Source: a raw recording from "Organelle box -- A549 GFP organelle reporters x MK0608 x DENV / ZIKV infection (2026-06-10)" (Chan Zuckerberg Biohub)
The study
Live A549 human lung adenocarcinoma cells carry one GFP organelle marker and one mCherry virus reporter. Wells combine no infection, dengue or Zika virus with MK-0608, an inhibitor of viral genome replication, or its solvent DMSO.

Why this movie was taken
It is an uninfected, DMSO-treated control field (well 03), one of nine such fields with this marker; fields may overlap and are not independent replicates. Top left: GFP-TOMM20 (mitochondrial outer membrane), a maximum projection that may not span the whole cell depth. Top right: label-free phase, one plane. Bottom left: mCherry pAL17, a Zika translocation sensor; from general knowledge, such sensors are anchored in the endoplasmic reticulum and move into the nucleus once cut by viral protease. Bottom right: merge, GFP green, mCherry magenta. Spinning-disk confocal; 0.352 µm per pixel; four frames at 0, 6, 12 and 18 h after the first, so cells can move, divide or detach unseen. Contrast is fixed, gamma 0.7; bright parts can saturate. No correction for bleaching, drift or focus.

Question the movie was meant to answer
Without virus or drug, how do the mitochondria, the sensor's distribution and the cells look over 18 h, and does anything change?

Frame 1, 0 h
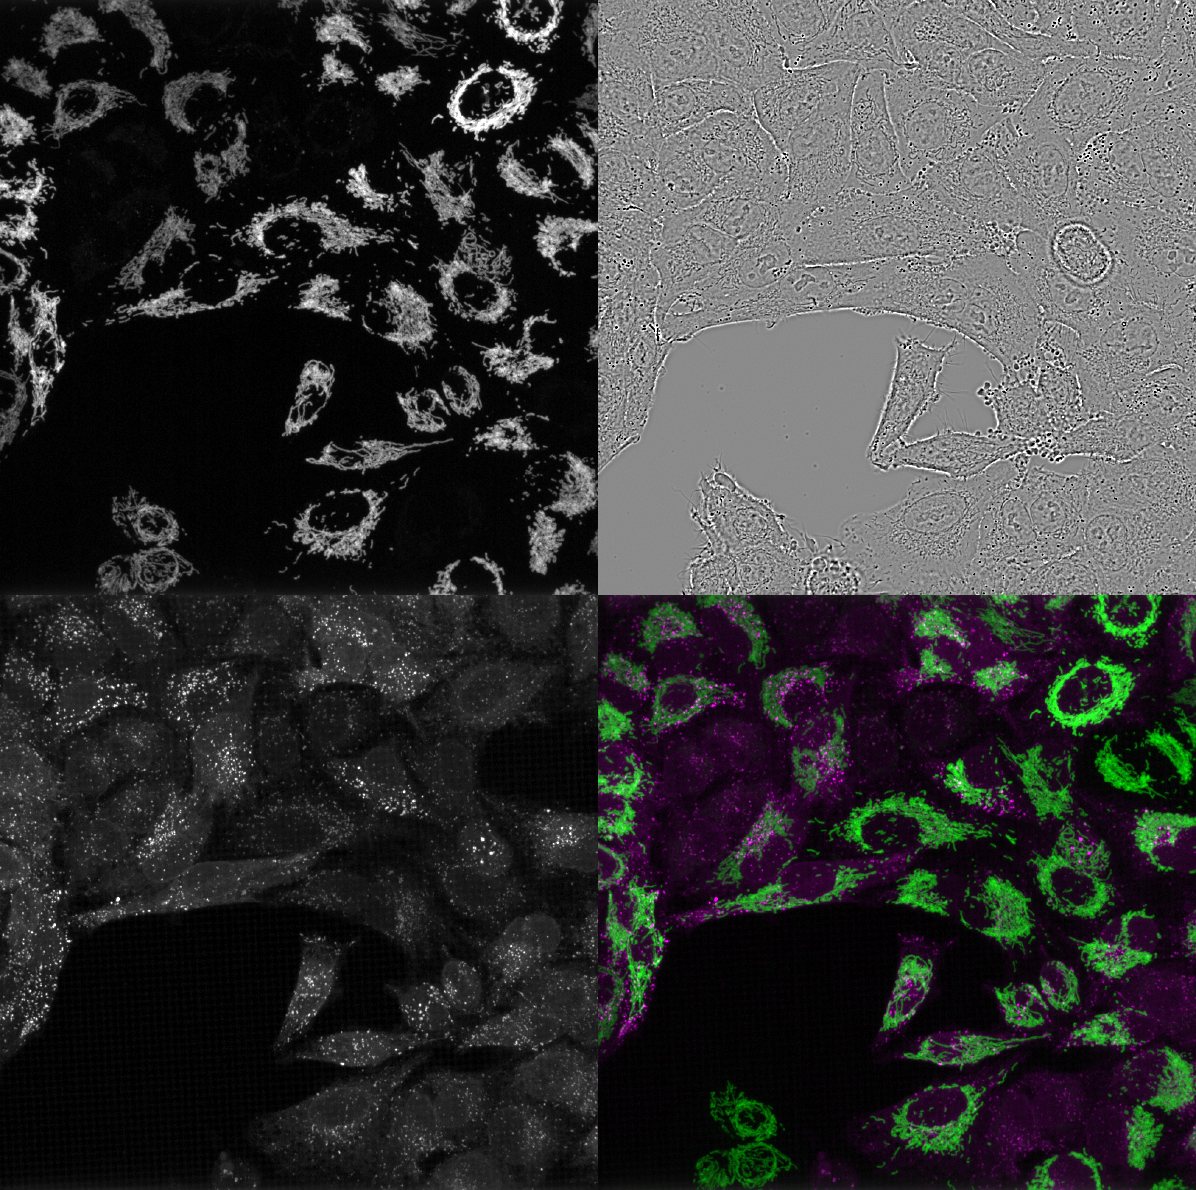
These are A549 lung epithelial cells in an incomplete sheet, attached to one another and bordering about 6,800 µm² of bare substrate that they could migrate into. Their mitochondria normally fuse, divide and travel along microtubules, and GFP-TOMM20 marks the outer membrane. The Zika sensor should stay outside the nucleus, tethered to the ER, until viral protease cuts it. With no virus or inhibitor, this field shows how much mitochondria, sensor and cells vary by themselves over 18 h.

At the start the cells look largely healthy: spread, with clear nuclei and nucleoli in phase. Their mitochondria form dense tubular networks around the nucleus, with shorter pieces toward the periphery, so the networks are not broadly fragmented. Some cells have almost no TOMM20 signal, and the small cluster at the lower edge of the gap has mitochondria but little sensor, so expression is uneven.

The sensor appears as a diffuse haze plus bright puncta, often beside the nucleus; these may be lysosomes holding mCherry or aggregates. Several nuclei are about as bright as their cytoplasm, so faint nuclear signal alone cannot indicate infection here.

Two cells have rounded up, either for mitosis or because they are detaching. The one inside the sheet has mitochondrial tubules spread through its body, which suits mitosis; the other, beside the lower cluster, has almost no TOMM20 signal and is cut by the edge of the field. Slender cells in the gap lie beside fine threads, probably retraction fibres left by a withdrawing edge.

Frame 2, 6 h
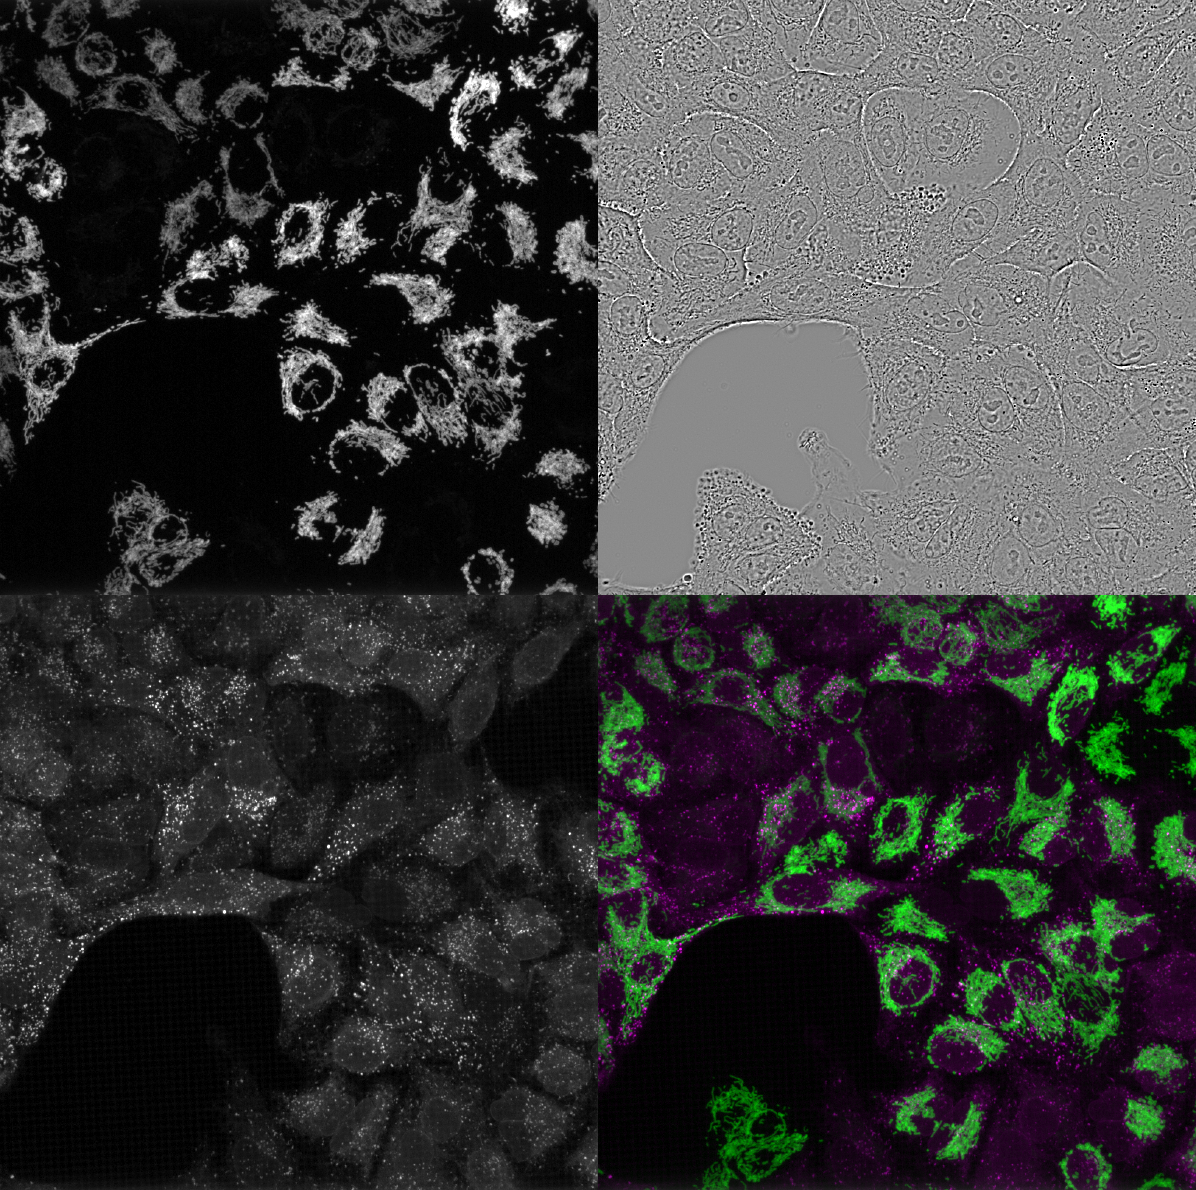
The sheet is closing its gap unevenly, and the bare area in view has shrunk from about 6,800 to 4,800 µm². On the right, where slender cells had stood apart, a continuous margin with broader cells now occupies the substrate, so spreading and crawling probably outpaced any withdrawal there. Next to the lower cluster, a very flat cell with little TOMM20 and faint sensor reaches into the gap with a thin lobe more than 20 µm long, an actively crawling front. The upper border has barely advanced and remains a smooth concave arc, with mitochondria lined up in a thin cell extension along its left part. In other epithelia, concave edges favour contraction of an actin cable and convex ones favour crawling (PMC12527913). That fits a border under tension between anchored ends, though actin is unlabelled here.

Mitochondria remain tubular. Many networks sit compactly around or beside the nucleus, probably reflecting cell shape and crowding, and there is no sheet-wide fragmentation. The sensor still forms puncta and haze, without a general shift into nuclei, as expected without viral protease.

Neither rounded cell is still there. The flat crawling cell lies about where the lower one was and has equally little TOMM20, so that cell may have respread, or divided first. The one inside the sheet may have divided, respread or detached; no clear daughter pair identifies its fate, and six-hour spacing prevents tracing.

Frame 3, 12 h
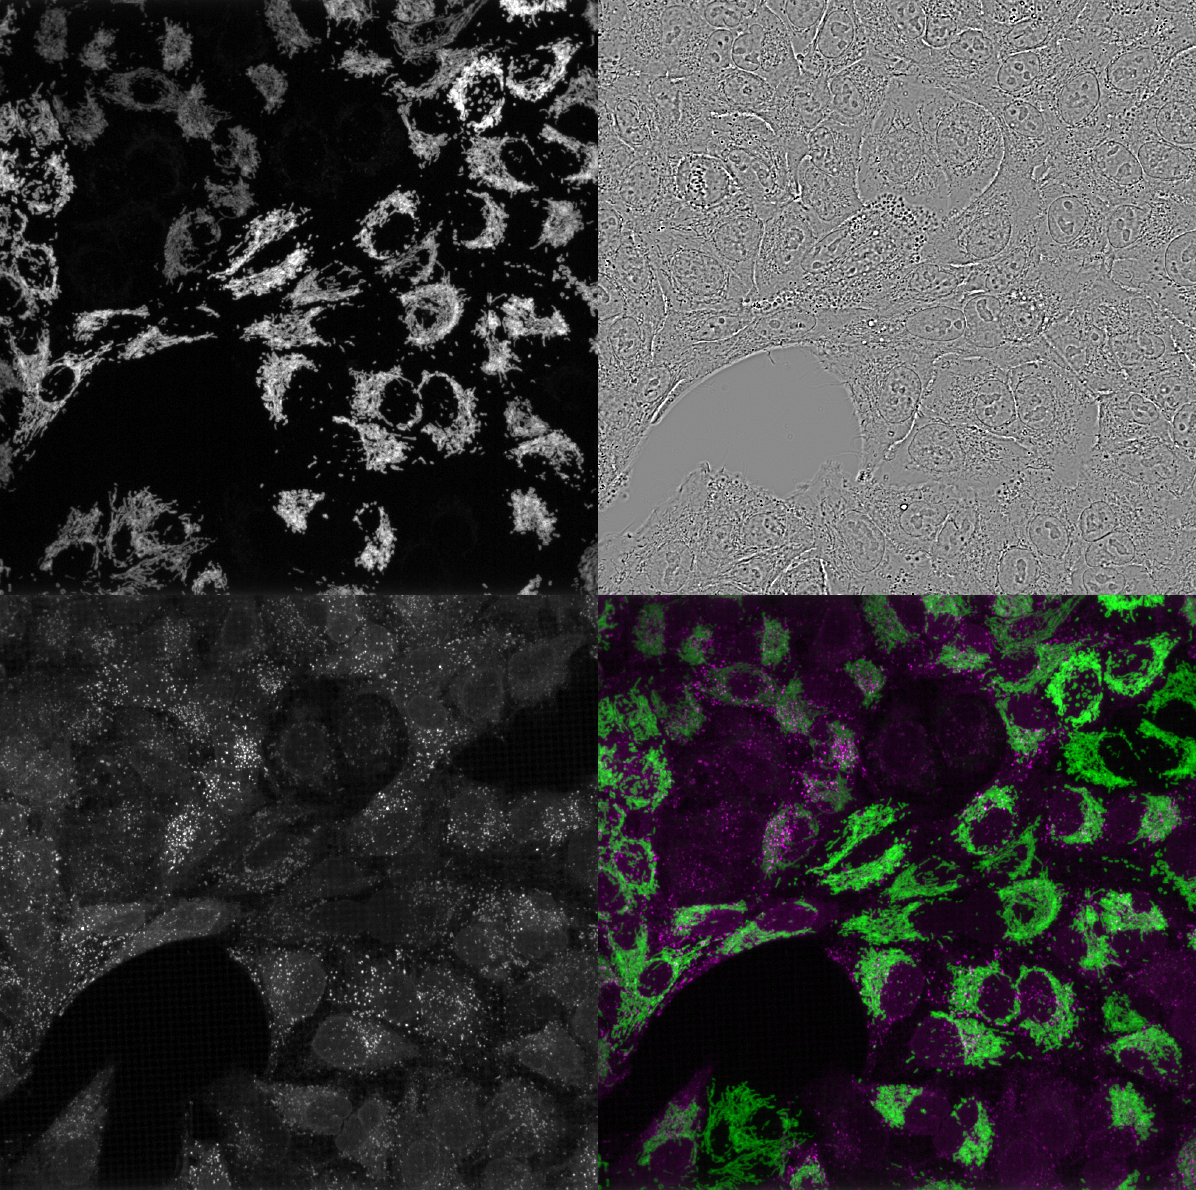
The gap is now closing from above and below at once, from about 4,800 to 2,800 µm², a loss close to that of the previous six hours. The upper border has moved in by roughly 7–14 µm while staying a smooth concave arc lined by elongated cells with parallel mitochondria. This is the shape expected if tension along the edge helps pull it in, although crawling could add to it. From below, the advance comes mostly from the flanks of the lower cluster. A sensor-bearing cell, probably arrived from outside the field, now fills its formerly open side with a ragged front, while on the other side the flat cell has drawn back its thin lobe and broadened. The cluster's own foremost edge has hardly moved, but its mitochondria fan outward as long tubules, probably along microtubules as the cells flatten between their new neighbours.

Division also contributes to the sheet: in the upper left part, a rounded cell about 18 µm across and nearly without TOMM20 signal has a dense bar about 11 µm long across a clear interior. This is probably a metaphase plate, though DNA is unlabelled.

Some cells within the sheet have short, rod-like mitochondria, but free-lying pieces average about 2.5 µm, as at 6 h, so there is no measurable shift toward fission; crowded networks around nuclei cannot be measured this way. The sensor stays as haze and puncta, unevenly expressed, with no sheet-wide nuclear shift, which sets the uninfected baseline.

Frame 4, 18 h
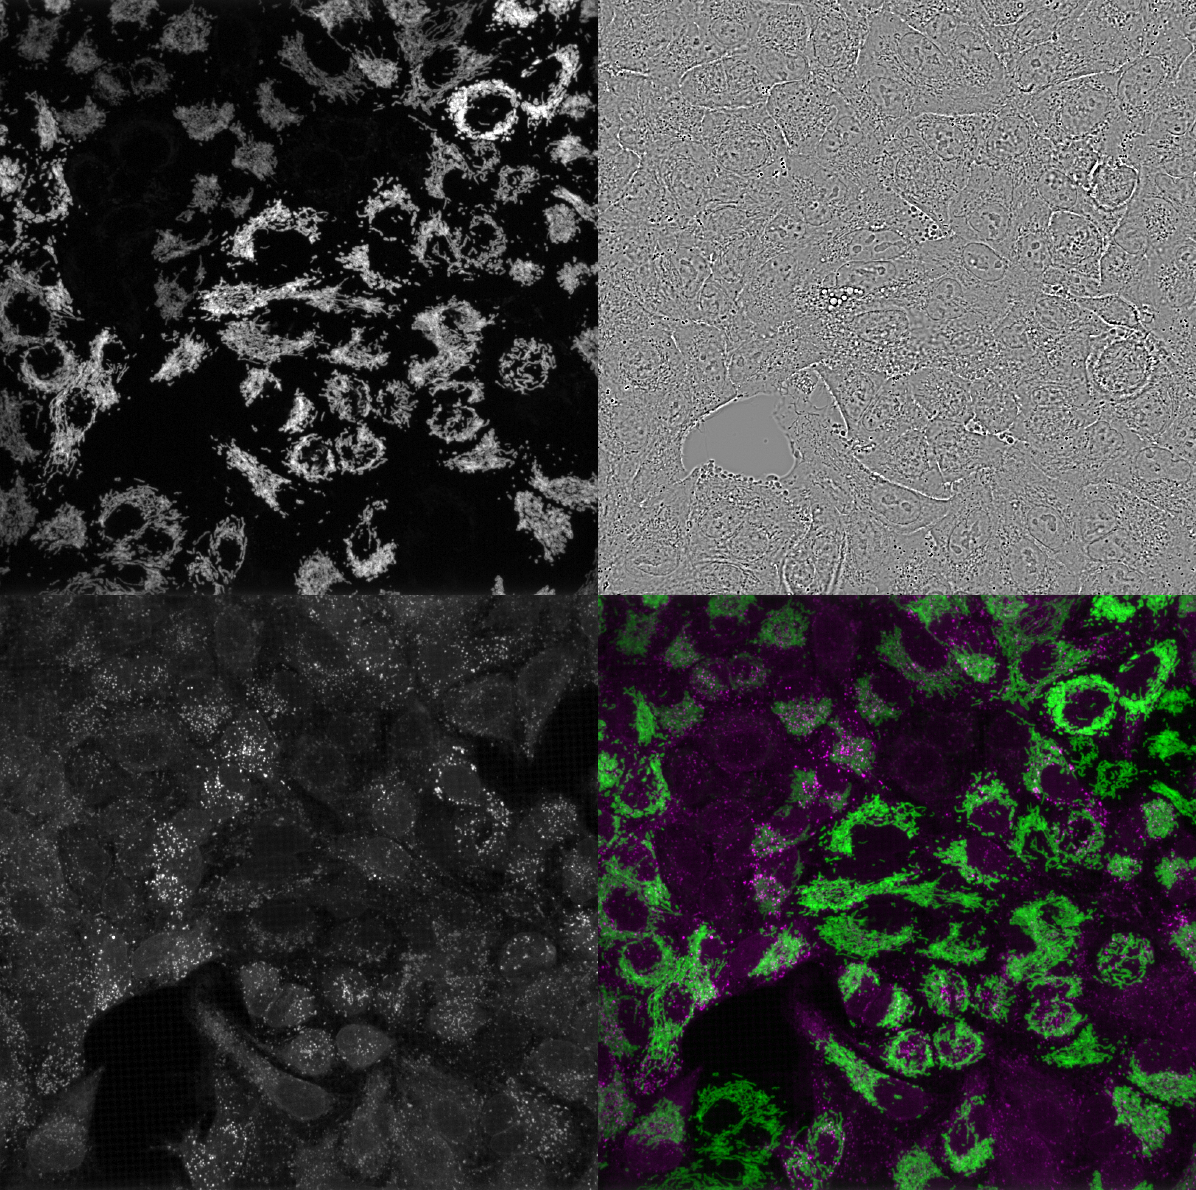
The gap is now nearly closed, down to about 700 µm² or a tenth of its first area, with another 2,100 µm² covered since 12 h. The upper border keeps coming in, by about 14 µm, and the sides move further, about 18 µm on the left and over 25 µm on the right, while the lower front has barely moved. The remaining hole is small and smoothly rounded along its upper side. Spreading and contraction along that edge could both be drawing the sheet in. On the right a thin, flat cell forms the rim, with an elongated sensor-bearing cell just behind it, which points to crawling on that side. In the lower cluster, mitochondria curve around the nuclei rather than fanning outward, as if spreading has eased.

Beside the gap, four small cells in two pairs occupy roughly the place of two large sensor-bright neighbours. They are probably daughters, though migration could do the same. Farther right, a cell has rounded up, its mitochondria separate tubules across the whole cell, which suits mitosis but does not prove it. A smaller rounded cell near the sensor-poor patch, bordered by vesicles, could be dividing or detaching.

Other networks remain tubular or rod-like. Sensor puncta are concentrated in a few cells, and some compact cells have bright nuclear regions, possibly from thickness, but no sheet-wide nuclear shift appears. Closure and probable division dominate this baseline.

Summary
A549 cells form an adherent epithelial sheet whose free margin migrates over bare substrate while cells inside it keep moving and dividing. Mitochondria follow cell shape: microtubules normally carry them into spreading cytoplasm, and fusion and fission set their length. At 0 h spread cells with tubular mitochondrial networks border a large gap containing slender cells. The bare area in view falls almost steadily, about 6,800, 4,800, 2,800 and 700 µm², but the advancing side changes. By 6 h the right margin is continuous and a flat cell crawls in from below. By 12 h the smooth upper arc has come in by roughly 7–14 µm while cells on both flanks of the lower cluster fill in below. By 18 h the upper, left and right sides leave a small hole. Crawling probably dominates at ragged or lobed fronts, and contraction may contribute along the concave arc, as in other epithelia (PMC12527913). A rounded cell with a probable metaphase plate at 12 h and two pairs of small cells at 18 h point to division; other rounded cells at 0 and 18 h are compatible with it. No division was followed to its end. The sensor stays as haze and puncta.

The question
The movie answers this for the field in view. All four frames show mainly tubular or rod-like mitochondria gathered around nuclei, without sheet-wide fragmentation; free-lying pieces average 2.5–2.7 µm throughout, although crowded networks could not be measured. Sensor puncta and haze persist unevenly, with no general move into nuclei. Nucleus-sized bodies more than about twice as bright as their surroundings number only 2–5 per frame here, whereas in one Zika-infected, DMSO-treated field they rise from 8 to 38. Some nuclear regions still match or exceed their cytoplasm, notably in compact cells at 18 h, so faint nuclear signal is not specific to infection. What clearly changes is gap closure and local cell shape, and two other uninfected fields of the same well also close their gaps. Six-hour spacing prevents tracking of cells, fates or mitochondrial dynamics, and uncorrected bleaching makes brightness trends unreliable.

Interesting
1. A very broad, flat domain nearly lacking TOMM20 signal and dim for the sensor, with two large nuclei inside one rounded outline, lies above the gap at 6 and 12 h. It looks like one binucleate cell, but two neighbouring TOMM20-poor cells with separate outlines occupy this place at 0 h and an internal boundary is visible later, so two adjoining cells, perhaps sisters, are more likely. Membrane and DNA staining would decide; mitochondrial antibody would test whether only the transgene is silent.

2. Cells with normal TOMM20 but little sensor persist as a patch at the upper right in all frames, and cells with dimmer TOMM20 and little sensor form the lower cluster. Heritable silencing or loss of the sensor within clones is plausible, with moderate confidence. Such cells would be missed when scoring infection. Sorting, regrowth and transgene copy-number measurement would test it.

3. Conspicuous vesicles collect in cells above the gap at 6 and 12 h, with larger ones at 18 h. They could be lipid droplets, lamellar bodies or swollen endosomes; identity and continuity are uncertain. Neutral-lipid dye, LAMP1 staining and faster imaging would distinguish these.

